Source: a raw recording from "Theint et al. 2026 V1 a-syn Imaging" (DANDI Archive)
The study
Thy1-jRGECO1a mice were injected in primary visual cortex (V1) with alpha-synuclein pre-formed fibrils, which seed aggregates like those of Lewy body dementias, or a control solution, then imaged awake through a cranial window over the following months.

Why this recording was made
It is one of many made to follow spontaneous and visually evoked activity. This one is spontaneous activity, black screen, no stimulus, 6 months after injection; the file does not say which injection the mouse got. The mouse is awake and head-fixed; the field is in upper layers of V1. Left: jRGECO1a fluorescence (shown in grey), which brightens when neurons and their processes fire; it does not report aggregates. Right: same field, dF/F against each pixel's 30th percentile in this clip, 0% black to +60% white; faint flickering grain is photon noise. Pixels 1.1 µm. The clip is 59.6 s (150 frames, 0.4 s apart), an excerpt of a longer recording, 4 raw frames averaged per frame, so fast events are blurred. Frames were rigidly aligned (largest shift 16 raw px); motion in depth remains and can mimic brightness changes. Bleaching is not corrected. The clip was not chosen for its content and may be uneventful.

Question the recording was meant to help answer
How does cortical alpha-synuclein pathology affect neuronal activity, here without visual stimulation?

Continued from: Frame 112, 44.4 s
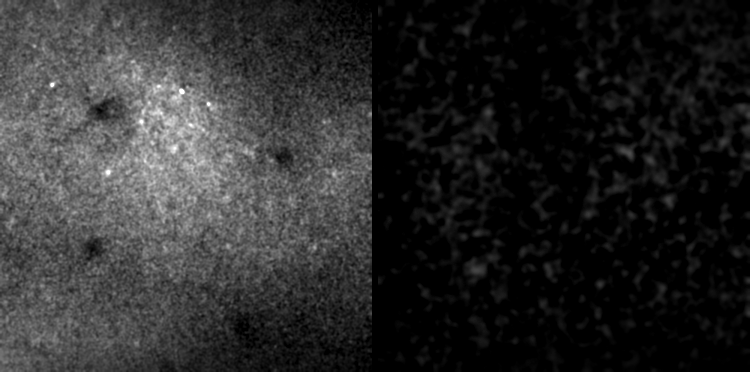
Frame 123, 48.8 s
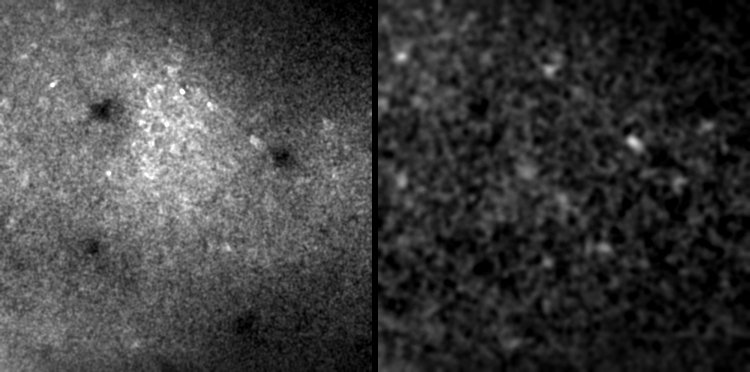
One structure at the left edge, probably a small soma or thick process, gives the clearest sign of local firing in this interval. It lies at the site that fired from 14.4 to 17.6 s. It is absent at 46.0 s, surges by 46.4 s, stays nearly steady through 47.6 s and drops by more than half at 48.0 s. Over a second of steady signal means sustained spiking, and the sudden drop matches the rapid clearance of jRGECO1a in these mice once spiking stops.

The neuropil itself rises and falls repeatedly. It is up at 45.2 s, loses about 16% in one step at 45.6 s, the steepest fall so far, recovers to 46.4 s, is lower at 48.0 s and back at 48.8 s. All regions share the steep fall, and puncta and fine structure do not change, so a pause in common input or a field-wide change in detected light explains it better than movement in depth. The full recovery makes bleaching a poor explanation.

The structure at the upper edge of the bright neuropil fires again at 48.4 s, fading at 48.8 s. The structure beside the right vessel, active at 18.0–18.8 s, brightens at 48.8 s, so it is probably the same cell firing again.

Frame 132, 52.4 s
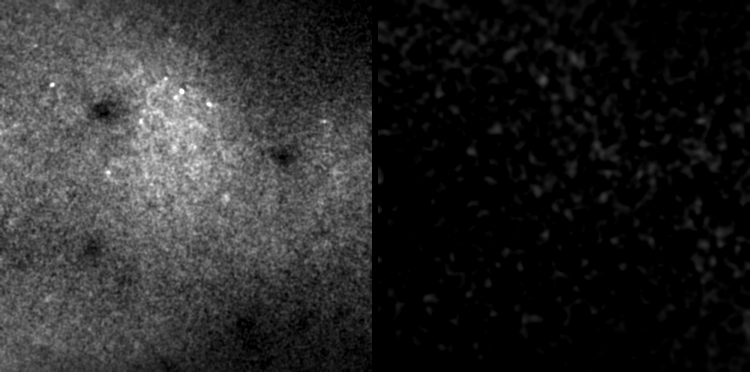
The neuropil reaches a broad calcium peak at 49.6 s, strongest toward the upper left, and then falls in uneven steps to a low at 52.4 s, while several compact structures fire around the peak. At 49.2 s a left-edge structure, one near the upper-left corner and the one beside the right vessel are all bright. At 49.6 s the site in the bright neuropil that fired from 12.4 to 14.0 s becomes strong; it is weaker at 50.0 s and barely detectable at 50.4 s, as a burst ending would be, though the falling neuropil steepens its decay. The structure beside the right vessel stays high from 48.8 to 49.6 s and is mostly gone by 50.0 s, which fits firing for about a second and rapid clearance.

Shared drive probably recruited these sites together, because the fine structure and persistent puncta do not shift at the peak or during the fall.

Two left-edge structures then brighten separately, at 50.4 and 51.2 s; the second is the one active from 22.4 to 26.0 s. Both are gone by 52.0 s. In the final fall the left side and lower left lose the most, so the lower-left neuropil is not spared this time.

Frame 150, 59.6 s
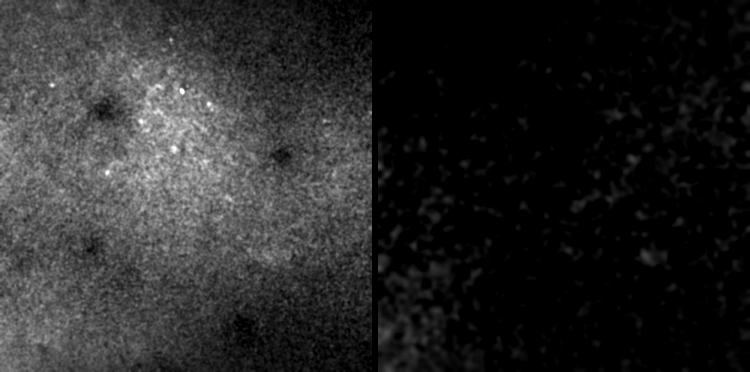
The network ends the clip as it ran throughout, with sparse structures raising calcium in turn over a fluctuating neuropil. The best firing candidate is the left-edge structure that also fired at 14.4–17.6 and 46.4–47.6 s. It is raised from 53.6 to 55.6 s, rising and falling between moments, and leaves a trace at 56.0 s; with a fast indicator this is repeated spiking, not one slow decay. A second site at the extreme left edge is raised at 54.0 and 54.8 s.

The neuropil is modestly raised at 53.2 s, falls to about 15% below its median at 56.4 s, one of the deepest lows of the clip, recovers by 58.0 s and is mostly low again at 59.6 s, with the lower left spared. At 56.0 s a compact structure above the left vessel shines against the fall, at a site also raised at 9.6 and 14.0 s, so local firing is likely.

At 58.0 s the spot below the left vessel returns beside its unchanged punctum, again favouring firing, and at 59.2 s the structure at the upper edge of the bright neuropil fires strongly once more. The clip shows no sustained, field-wide hyperactivity or silence, and cannot attribute this pattern to alpha-synuclein.

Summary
Upper-layer V1 neurons exchange recurrent excitation under local inhibition; spikes admit calcium, which brightens jRGECO1a until it is cleared. In these mice half the signal is lost in 110–180 ms (PMC6181368), so events that vanish within 0.4 s are expected and longer ones need repeated spiking. Facing a black screen, this network showed sparse, staggered activity over a fluctuating neuropil.

The same soma-sized structures, about 10–12 µm wide, fired again and again. One at the upper edge of the bright neuropil fired at 7.2–7.6, 14.4–15.6, 48.4 and 59.2 s; two at the left edge at 14.4–17.6, 46.4–47.6 and 53.6–55.6 s, and at 22.4–26.0 and 36.4–36.8 s; one beside the right vessel at 18.0–18.8, 42.8 and 48.8–49.6 s; one in the bright neuropil at 12.4–14.0 and 49.6–50.0 s. An upper-left structure stayed raised from 33.6 to 37.2 s.

The neuropil also rose broadly (22.0, 30.4, 33.2, 36.0 and 49.6 s) and fell (6.0, 27.6, 31.2, 45.6 and 56.4 s, the last by 15% below its median). Puncta and fine processes stayed in focus through these swings, so shared synaptic or arousal-linked input is plausible; field-wide changes in detected light are not excluded. Clear movement in depth occurred only from 24.0 to about 26.8 s, when puncta faded. No sustained hyperactivity or silence appeared.

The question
This movie does not answer it. It shows what V1 activity can look like six months after injection: near quiet at 0.0 and 21.6 s, a diffuse rise strongest at lower left at 28.8 s, a broad rise at 36.0 s, and a mostly low signal at 59.6 s. In another cortical area, mice given fibrils in the striatum had more frequent and more synchronous spontaneous transients nine months later (PMC8643497), but none of what is seen here can be attributed to alpha-synuclein: the injection is unknown, aggregates are not labelled, and there is no control. Neuropil swings of similar size also occur in recordings from other mice of this dataset. An answer needs firing rates of identified cells compared across many mice, injections and months.

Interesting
1. A few structures fired repeatedly at fixed places while most of the field stayed quiet, and several of the same sites are active in the companion recording of this field with gratings. They could be a small set of highly active neurons. Confidence is good that they are real, moderate that they are somata. Volume imaging and trace correlation would test this.

2. The lower-left neuropil rose on its own slow schedule, 5–13% above the rest of the field for seconds at a time (about 26.4–31.2, 33.2–34.4 and 36.0–37.2 s), and so kept signal during several general falls, but not at 52.4 s. A locally driven patch of axons and dendrites fits best; a slight tilt too small to blur structure remains possible. A calcium-insensitive label and pupil and running records would separate these.

3. Some puncta, including the far-left one, persisted except while the tissue was displaced (24.0–26.4 s), without sustained dF/F. They are probably lysosomal indicator, known in these mice (PMC6181368), or lipofuscin. Confidence is moderate that they are not firing cells, low on identity. Spectral imaging, then LAMP1 and phospho-synuclein staining of the same field, would test this.

